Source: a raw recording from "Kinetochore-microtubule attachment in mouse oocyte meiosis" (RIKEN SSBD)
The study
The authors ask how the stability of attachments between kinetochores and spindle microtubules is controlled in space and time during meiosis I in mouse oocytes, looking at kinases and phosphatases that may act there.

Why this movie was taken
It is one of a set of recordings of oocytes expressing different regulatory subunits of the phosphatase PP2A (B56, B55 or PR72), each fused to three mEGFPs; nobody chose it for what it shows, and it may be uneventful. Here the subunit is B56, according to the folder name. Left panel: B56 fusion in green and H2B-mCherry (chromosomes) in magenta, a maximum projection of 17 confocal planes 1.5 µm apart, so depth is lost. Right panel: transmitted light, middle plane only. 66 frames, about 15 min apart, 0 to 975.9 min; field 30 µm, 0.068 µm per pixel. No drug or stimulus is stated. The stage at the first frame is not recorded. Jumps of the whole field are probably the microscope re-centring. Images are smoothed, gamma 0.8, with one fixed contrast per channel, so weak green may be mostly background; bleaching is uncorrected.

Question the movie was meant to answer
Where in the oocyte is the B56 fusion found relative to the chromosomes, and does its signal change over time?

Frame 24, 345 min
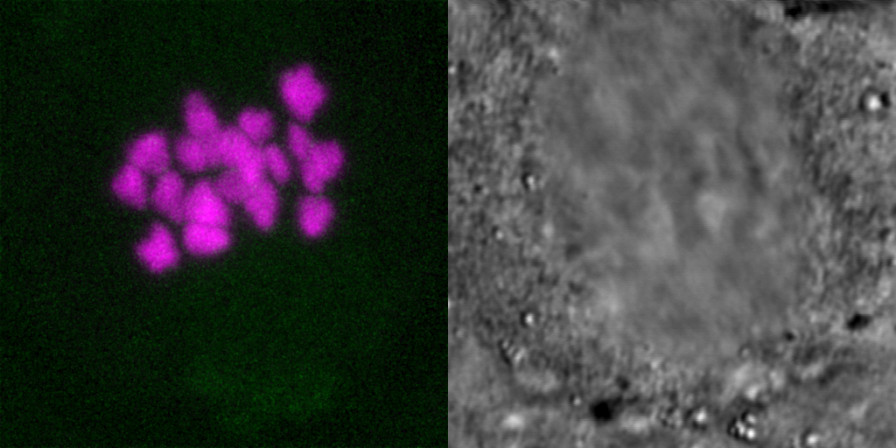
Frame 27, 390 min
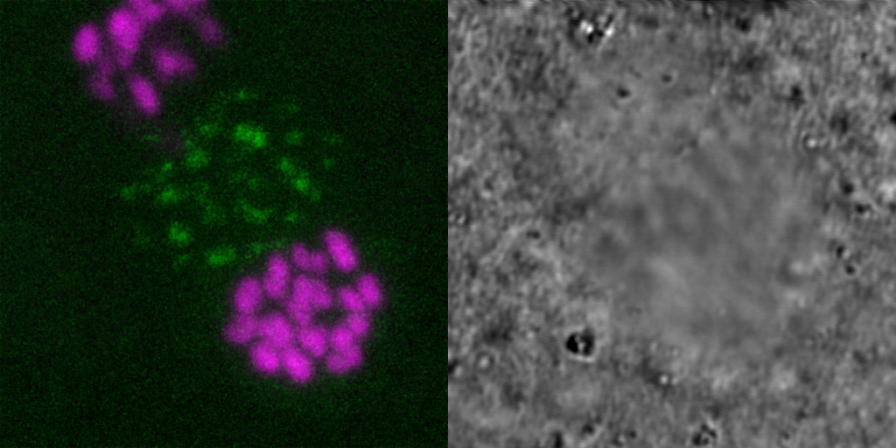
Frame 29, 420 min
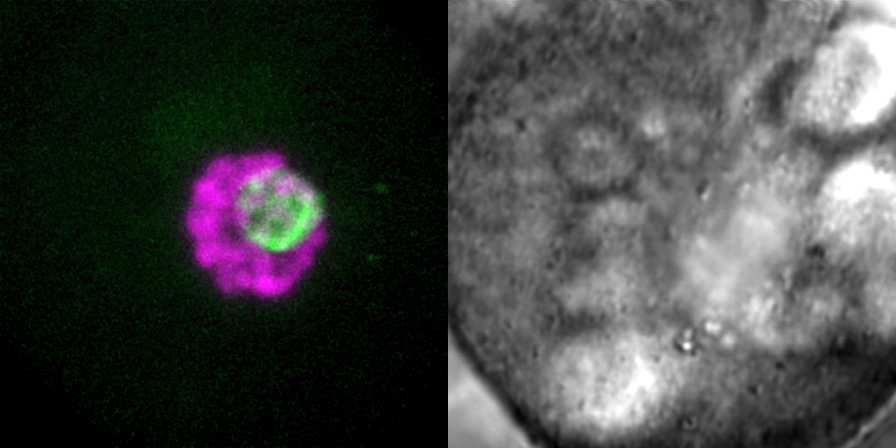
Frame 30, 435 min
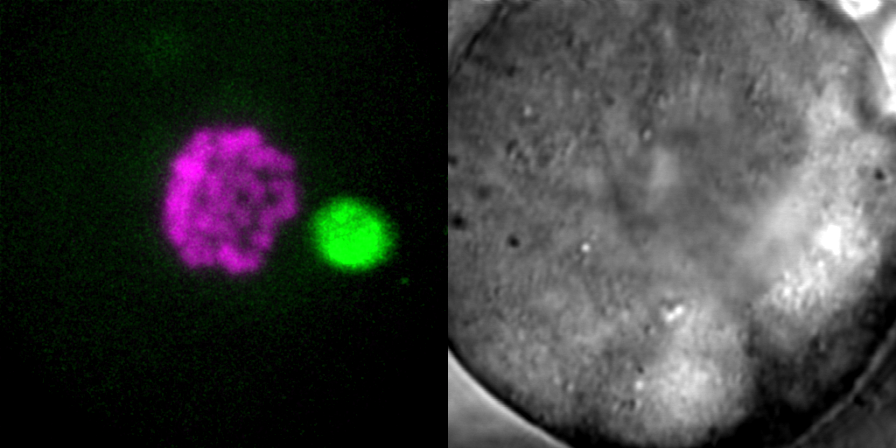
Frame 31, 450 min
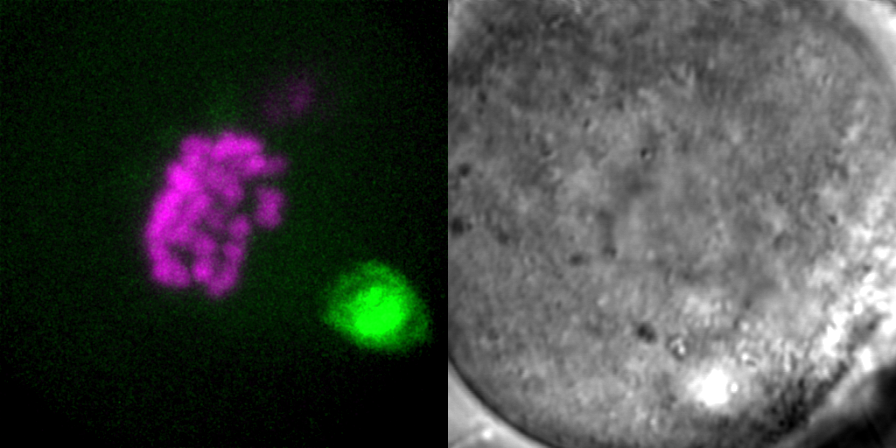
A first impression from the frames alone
B56 first becomes clear at anaphase I as many discrete patches between the homologues, not as one band or as centromere dots. Frames: no discrete B56 is clear on the bivalent band at 360 min. At 390 min there are many small separate patches spread across the inter-homologue zone, and by 405 min they are fewer, larger and elongated. H2B-mCherry does not brighten with them. Established: in mitotic cells PP2A-B56 acts at the central spindle with KIF4A and opposes Aurora B. Inference: the patch number looks of the same order as the 20 mouse bivalents, so each patch could mark one microtubule bundle, or material left between one homologue pair, which then merges laterally. The background asks about kinetochores and does not predict a midzone pool.

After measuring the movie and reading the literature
Phosphatase patches appear midway between separating chromosomes
In one of four mouse egg cells carrying a tagged phosphatase subunit, separate patches of it appeared midway between the separating paired chromosomes and within 45 minutes were replaced by one bright body; two of the other three showed a sheet or a later compact body there but no patches.

The patches are real in 1 of 4 B56 oocytes. In L15, green is nearly featureless until the homologues are well apart, then forms 5 to 22 segmented patches, depending on threshold, between the two sets, with no H2B and no red bleed-through. Fifteen minutes later they are larger at most thresholds. They are fewer at low thresholds but not at high ones. By frames 29-30 there is one compact body, 27 times background in frame 30.

This best fits a midzone pool followed by a midbody. Three of 4 B56 oocytes show a midzone or midbody-like body: L15, L23 with a sheet at the cleaving polar body, and L24 weakly. L4 shows none, with high background. Against the repeat, L24 frame 28 has sets at least 20.5 µm apart and only three tiny spots off the chromosomes. One B55 oocyte shows no midzone; the PR72 movie had no anaphase in the frames viewed.

The layout is less certain. I first read the patches as a plate of bundles seen nearly face-on. The ellipse would need a 52° tilt, more than the 48° that a 24 µm stack allows for this separation. A thick zone, or a moderate tilt, remains possible. The patches do not lie along the spindle axis. Maximum projection cannot create the signal but can merge patches and change count and shape, so the match to 20 bivalents, which runs from 5 to 42 by method, is not supported.

'Not centromere dots' does not hold for the group. L23 and L24 have many dots on chromosomes before anaphase; L15 and L4 do not, at this contrast. Whether that is isoform, expression or labelling cannot be told from the record.

Microtubule bundles, lateral merging and KIF4A are inferred and untested: no tubulin, KIF4A or PRC1 marker, no raw stacks, no 3mEGFP-alone control. Nearest paper opened: worm oocytes, where B56 occupies the central spindle in anaphase I; in mitosis KIF4A-PP2A-B56 acts at the central spindle. What is left is the mouse oocyte and the patchy form in one cell. Searches found no report, but the source paper was unreadable and may show it.

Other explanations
1. One patch per homologue pair (0.1): the count of about 20 depends on threshold; no H2B in patches; not excluded.
2. L15 carries another B56 isoform or a mislabelled construct (0.35; compatible with a midzone pool). For: no clear dots in MI or later, unlike L23 and L24. Against: the folder label, and L4 is also weak, so 2 of 4 oocytes lack clear MI dots. The record gives no isoform.
3. Contrast set by the bright midbody hides kinetochore B56 in L15 (0.25 as sole cause): ratios of 1.17-1.24 in frames 22-26 allow a faint pool.
4. Tag or overexpression artefact (0.15): no 3mEGFP-alone control. B55 L19 with the same tag shows no midzone, but n is 1 with poorer contrast.
5. Projection artefact (0.05 for the signal; open for its layout). Projection of 17 planes cannot create bright patches, but could place material from other depths between the sets, merge patches, alter their count and shape, and turn a plate into patches or a band. The first-frame timing is limited by 15 min sampling.
6. Autofluorescence, bleed-through or noise (0.03): absent one frame earlier, red not raised.

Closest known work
PMC7787666 (opened; nearest). Same: in C. elegans oocyte anaphase I, B56alpha/PPTR-1 is exclusively on the central spindle; PPTR-2 is there too. Different: worm; B56 on the midbivalent beforehand; no discrete patches in the passages read. Left as new: the mouse oocyte, and a patchy layout in 1 of 4 oocytes.
PMC7108865 (opened): cites Bastos 2014 for KIF4A-PP2A-B56 regulating the mitotic anaphase central spindle; Bastos itself not opened.
PMC12357305 (opened): review; B56 may pass from BubR1 to KIF4A in anaphase.
PMC7072534 (opened at keywords): mouse oocyte review; no midzone B56 in the passages returned.
PMC5268449 (opened at keywords): Kif4 in mouse oocytes, not B56.
PMC6398977 (opened at keywords): isoforms divided between centromere and kinetochore in mitosis.
Abstract only: PMC6616649, PMC8500333, PMC10979585: midzone bundles; central spindle compaction; KIFC3 at the mouse oocyte midbody.

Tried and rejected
Steep face-on tilt of 52°: withdrawn; it does not fit the 24 µm stack. The ellipse being perpendicular to the axis is weak support, since it is only modestly flattened (along/across ratio 0.80). Count of 20: rejected. Patch alignment along the axis: not found. Bleed-through: rejected. Late-frame spot counts unusable on near-black background. L4 off-chromosome detections are mostly edge or noise. L23 frames 26 and 27 gave one connected or one visible set, so no separation was measured. L7 and L12 not opened. No mouse oocyte report found.

